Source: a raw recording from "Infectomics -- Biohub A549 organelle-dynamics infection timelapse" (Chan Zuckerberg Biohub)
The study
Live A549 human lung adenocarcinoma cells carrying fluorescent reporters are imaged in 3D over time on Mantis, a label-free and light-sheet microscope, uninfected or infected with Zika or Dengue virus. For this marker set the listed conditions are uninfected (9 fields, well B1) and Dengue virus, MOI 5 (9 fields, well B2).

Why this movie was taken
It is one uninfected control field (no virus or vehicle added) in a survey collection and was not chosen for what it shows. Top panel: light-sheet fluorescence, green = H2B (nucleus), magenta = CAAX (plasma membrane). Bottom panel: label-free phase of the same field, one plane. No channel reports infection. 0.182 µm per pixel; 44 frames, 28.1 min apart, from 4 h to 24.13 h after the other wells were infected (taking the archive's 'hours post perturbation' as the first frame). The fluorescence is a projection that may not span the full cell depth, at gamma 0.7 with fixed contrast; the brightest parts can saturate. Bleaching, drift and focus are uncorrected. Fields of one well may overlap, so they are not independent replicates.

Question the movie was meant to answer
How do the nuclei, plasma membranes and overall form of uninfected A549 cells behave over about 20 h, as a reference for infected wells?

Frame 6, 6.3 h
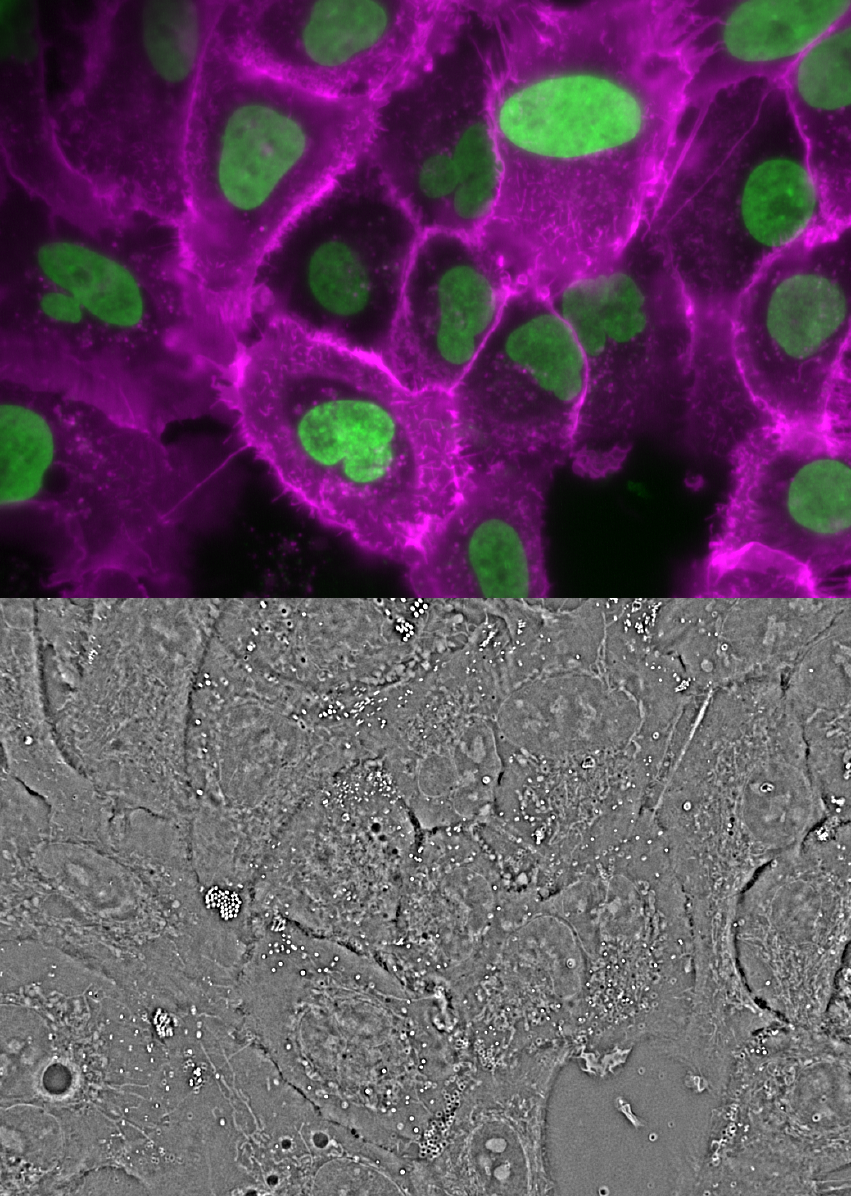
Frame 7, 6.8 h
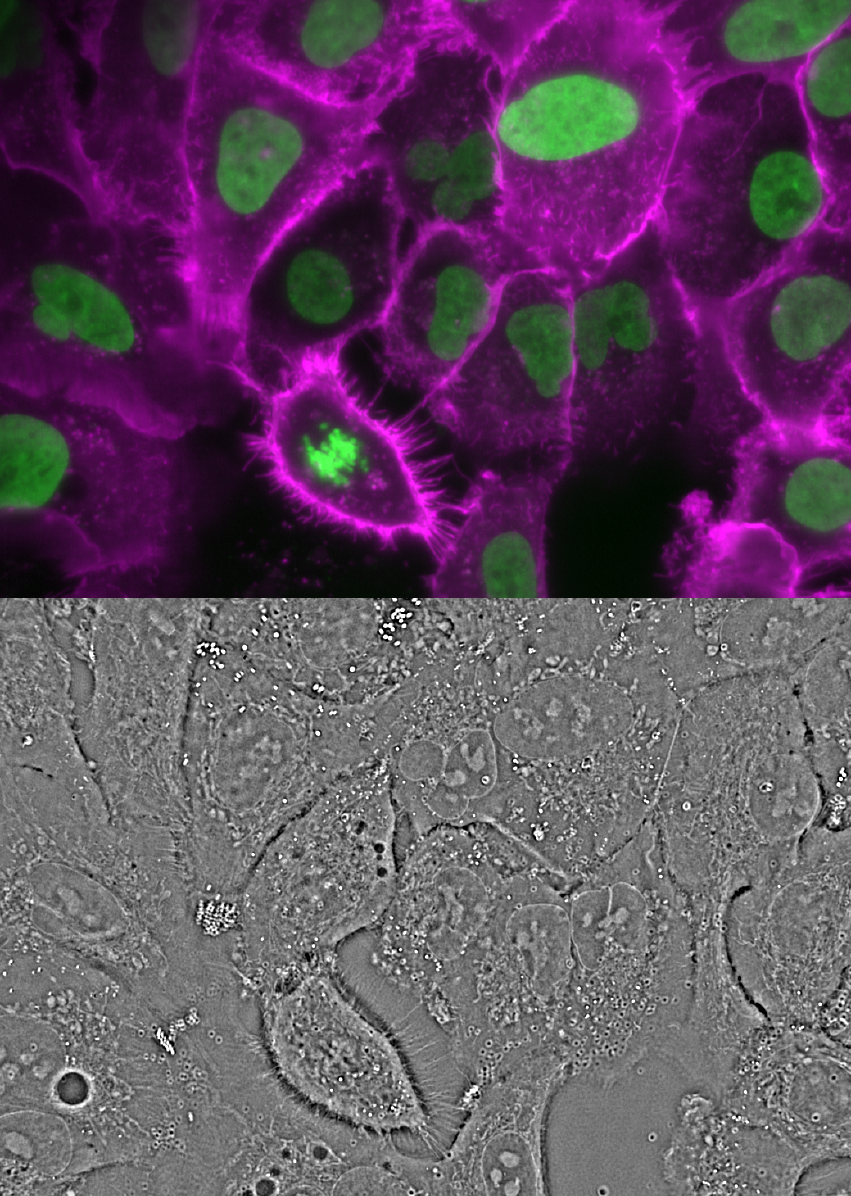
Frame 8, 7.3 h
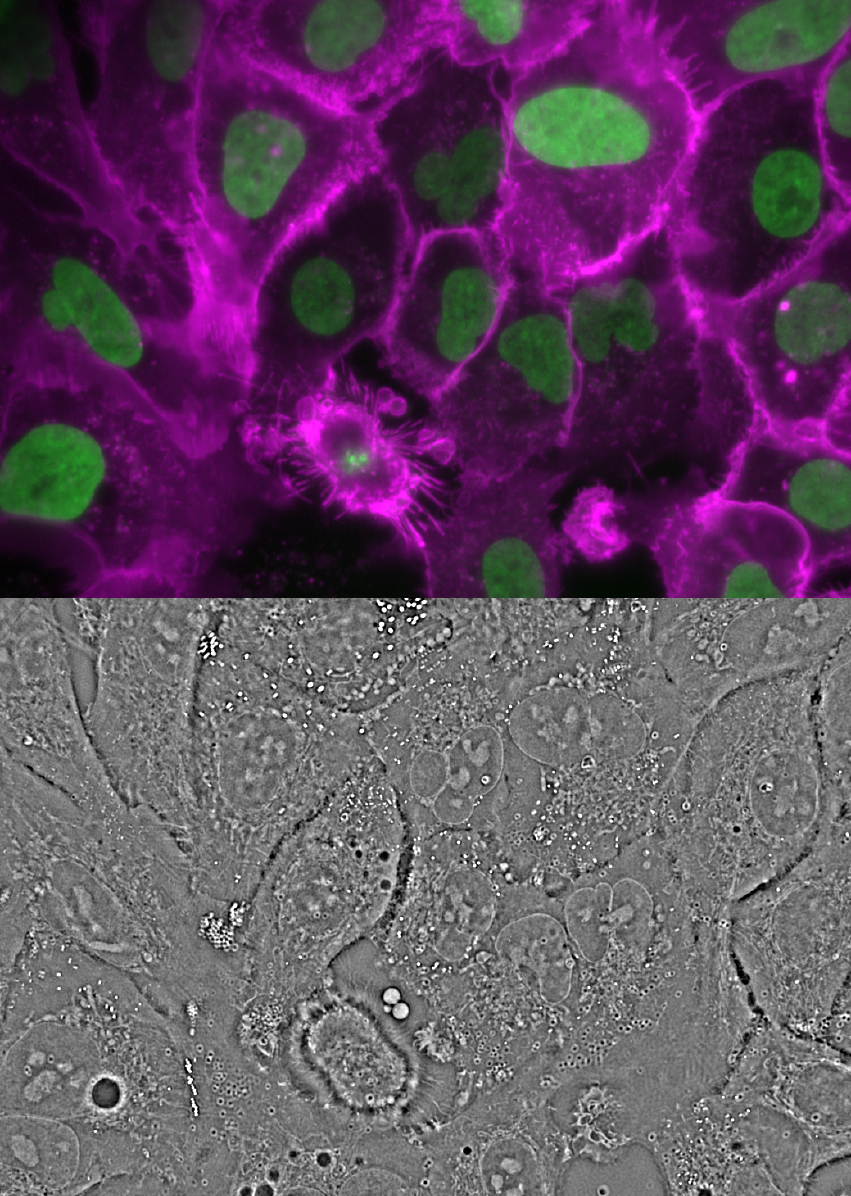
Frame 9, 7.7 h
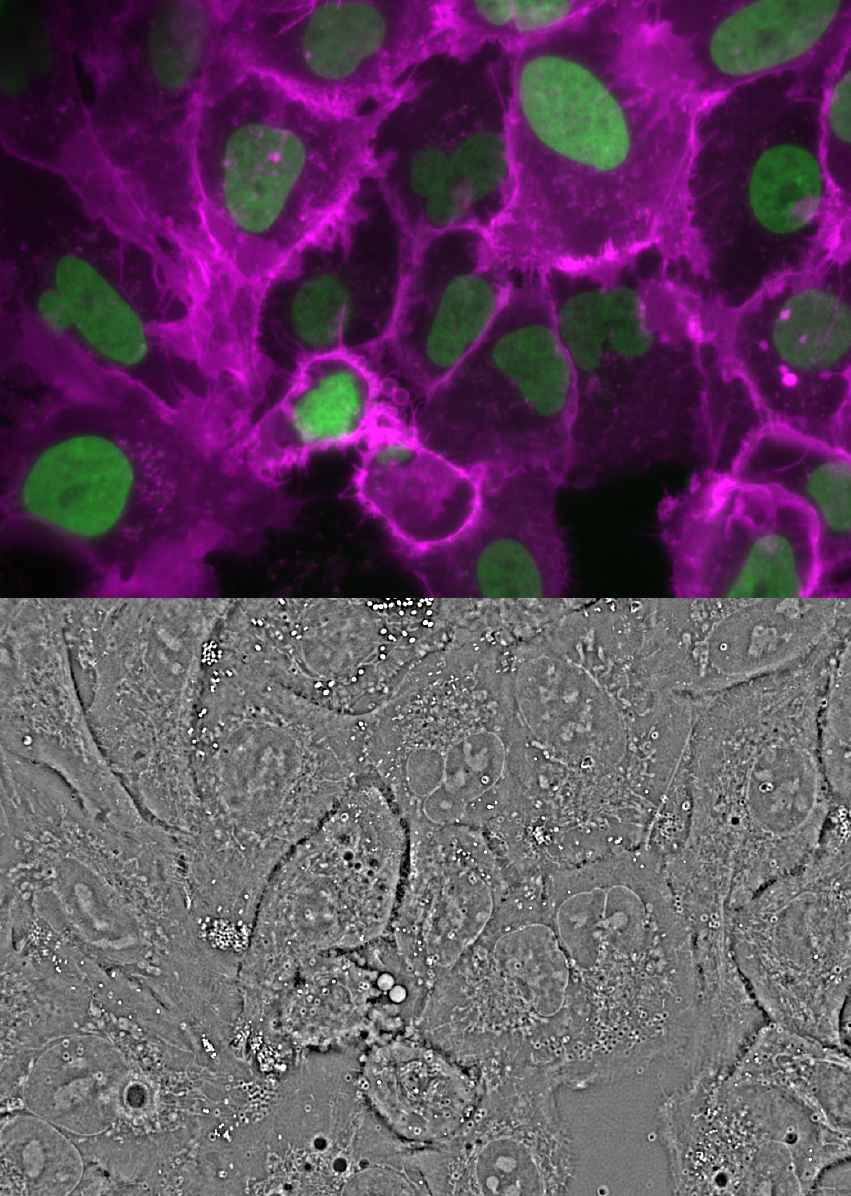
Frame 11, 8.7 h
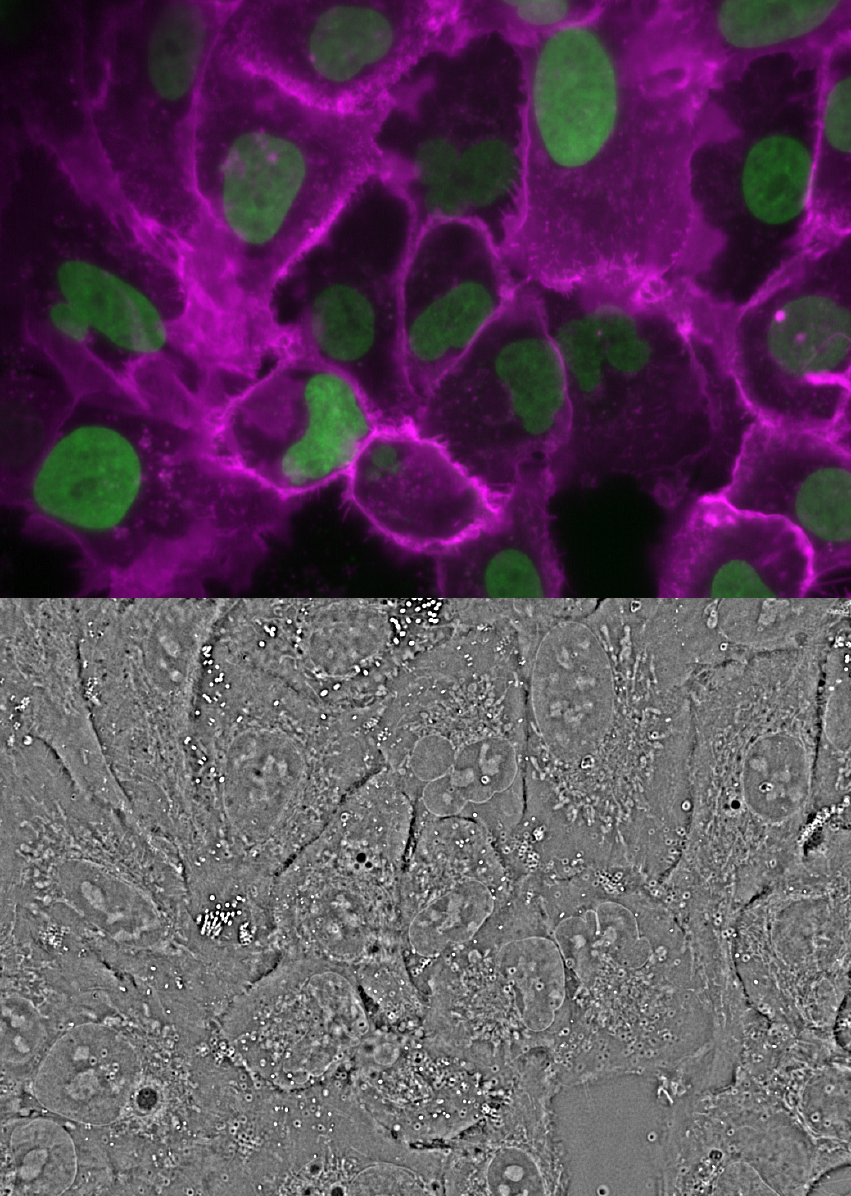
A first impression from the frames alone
A furrow formed while nearly all visible chromatin stayed in one half, then regressed. Seen: the condensed chromosome mass is near the cell centre at 6.8 h. At 7.7 h the furrowed cell has a bright chromatin mass in the upper body and only a dim sliver in the lower. By 9.1 h the CAAX partition is gone. No separated anaphase masses appear in any frame. Known: cells leaving mitosis with a monopolar spindle can furrow beside an undivided chromosome mass, making an almost anucleate lobe that later rejoins. Inference: this could be such a monopolar or displaced-spindle exit, rather than a normal anaphase later blocked by a bridge. With 28 min sampling, a brief anaphase could have been missed.

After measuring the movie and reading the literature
A dividing cell kept almost all its DNA one-sided
One uninfected lung cancer cell pinched in two soon after its chromosomes condensed, with about 95% of its visible DNA in one half, then rejoined into one cell with a single lobed nucleus and died about three hours later; why its DNA did not divide cannot be told from this film.

What cannot be tested comes first: there is no spindle marker, raw stack or fast sampling, so the cause of this event is open. What is seen is one cell.

A cell at the lower margin of an uninfected A549 field entered mitosis between 6.3 and 6.8 h. By 7.3 h it was short and blebbing, its visible chromatin between two membrane-ringed caps. At 7.7 h two bodies were present: the upper held one large chromatin mass, the lower a small fragment by the neck that became micronuclei. By 9.1 h the partition had gone, leaving one lobed nucleus and a micronucleus. The cell fragmented at 12.4 h.

After undoing the display gamma, the lower body held about 4-5% of the H2B signal. The same measure in six resolved ordinary divisions gave the smaller sister 38-49%. None of five other movies gave a clear second case, but at least three mitotic cells were unresolved.

Could the projection have produced it? A limited depth does hide nuclei here: one dengue-field body looks empty in one frame and has a nucleus in the next. I think it unlikely in this cell, because the lower body was flat and empty apart from micronuclei over successive frames and no second nucleus surfaced after rejoining. The H2B balance agrees but is loose: the retained nucleus kept 0.77-1.23 of the mother's signal, single daughters in three ordinary divisions 0.53-0.68, yet paired daughters summed above one and a fourth control failed. Frame 8 itself shows only a bottom slice.

The observation stands; the mechanism does not. Against the first reader's monopolar exit, chromatin lay between two caps, and mitosis was about as short as in ordinary divisions (3 frames against 2-3), whereas monopolar spindles usually cause a long arrest (established knowledge). I lean, at about even odds, to failed sister separation, perhaps after a brief unseen anaphase that collapsed. A multipolar division is possible too, since the mother's nucleus was already lobed.

The record has no paper. The nearest work I opened, PMC11830093, shows anaphase failure with chromosome masses collapsing into abnormal nuclei after induced protein loss; cut telophases (PMC1820851), monopolar furrowing (PMC3672163) and furrow regression on trapped chromatin (PMC3343085) are also known. What is left as new is one undrugged example combining these steps: a single case of a known kind.

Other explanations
1. Monopolar or displaced-spindle exit (first reader), about 0.25. For: undivided mass in one body, nearly empty other body, regression. Against: chromatin between two caps at frame 8; no prolonged mitosis, which monopolar spindles usually cause (established knowledge). Not excluded: poles not visible.
2. Multipolar division of a polyploid mother with nearly all chromosomes in one body, about 0.13. For: lobed mother nucleus, lobed product, micronuclei. Against: only two bodies, no tripolar plate seen.
3. Ordinary anaphase, with both masses drawn into one body before 7.7 h, about 0.10. For: the sampling gap; the nucleus becomes deeply lobed later. Against: one compact mass at frame 9.
4. Second nucleus outside the projected depth, about 0.04. For: it happens (dengue-field body empty at frame 23, nucleus at frame 24), and the conservation test is loose. Against: lower body flat and empty at frames 10-11; no second nucleus after rejoining.

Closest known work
Nearest: PMC11830093 (SRBD1, passages opened). Same: H2B live imaging, brief anaphase attempt, masses collapse together and decondense into abnormal nuclei. Differs: induced degradation; the passages read do not describe a furrow with a near-empty half.
PMC1820851 (Rad21, passages opened): non-cleavable cohesin gives cut telophases, cytokinesis on unsegregated chromosomes; induced and fixed cells.
PMC3672163 (MKlp2/Aurora B, passages opened): furrowing in drug-induced monopolar cytokinesis, and furrow regression after depletion or inhibition; HeLa.
PMC3343085 (telomere dysfunction, passages opened): trapped chromatin makes the furrow regress, but with two masses, binucleation 4.6-12 h after anaphase.
PMC5438690 (spheroids, passages opened): spontaneous failed cytokinesis, but chromosomes separate and binucleate cells result.
Left as new: only one undrugged A549 example that combines these steps, with a chromatin share measured.

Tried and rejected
Fixed-threshold ROI sums merged neighbours and were replaced by local segmentation. Some 'micronucleus' seeds captured the main nucleus; discarded. Dengue-field left cell (frames 17-27): a body that looked empty had an out-of-depth nucleus; its mitosis was also longer; not measured. Dengue-field frames 31-36: one visible mass in an elongated body, no furrow seen, sister perhaps out of depth; unresolved. Field 000001 bottom-edge cell, frames 29-32: no visible H2B, unresolved. Field 000000 edge division: partly outside the field, not measured. Field 002002 conservation control failed. Not run: raw z-stack, spindle poles, fast sampling (not available).

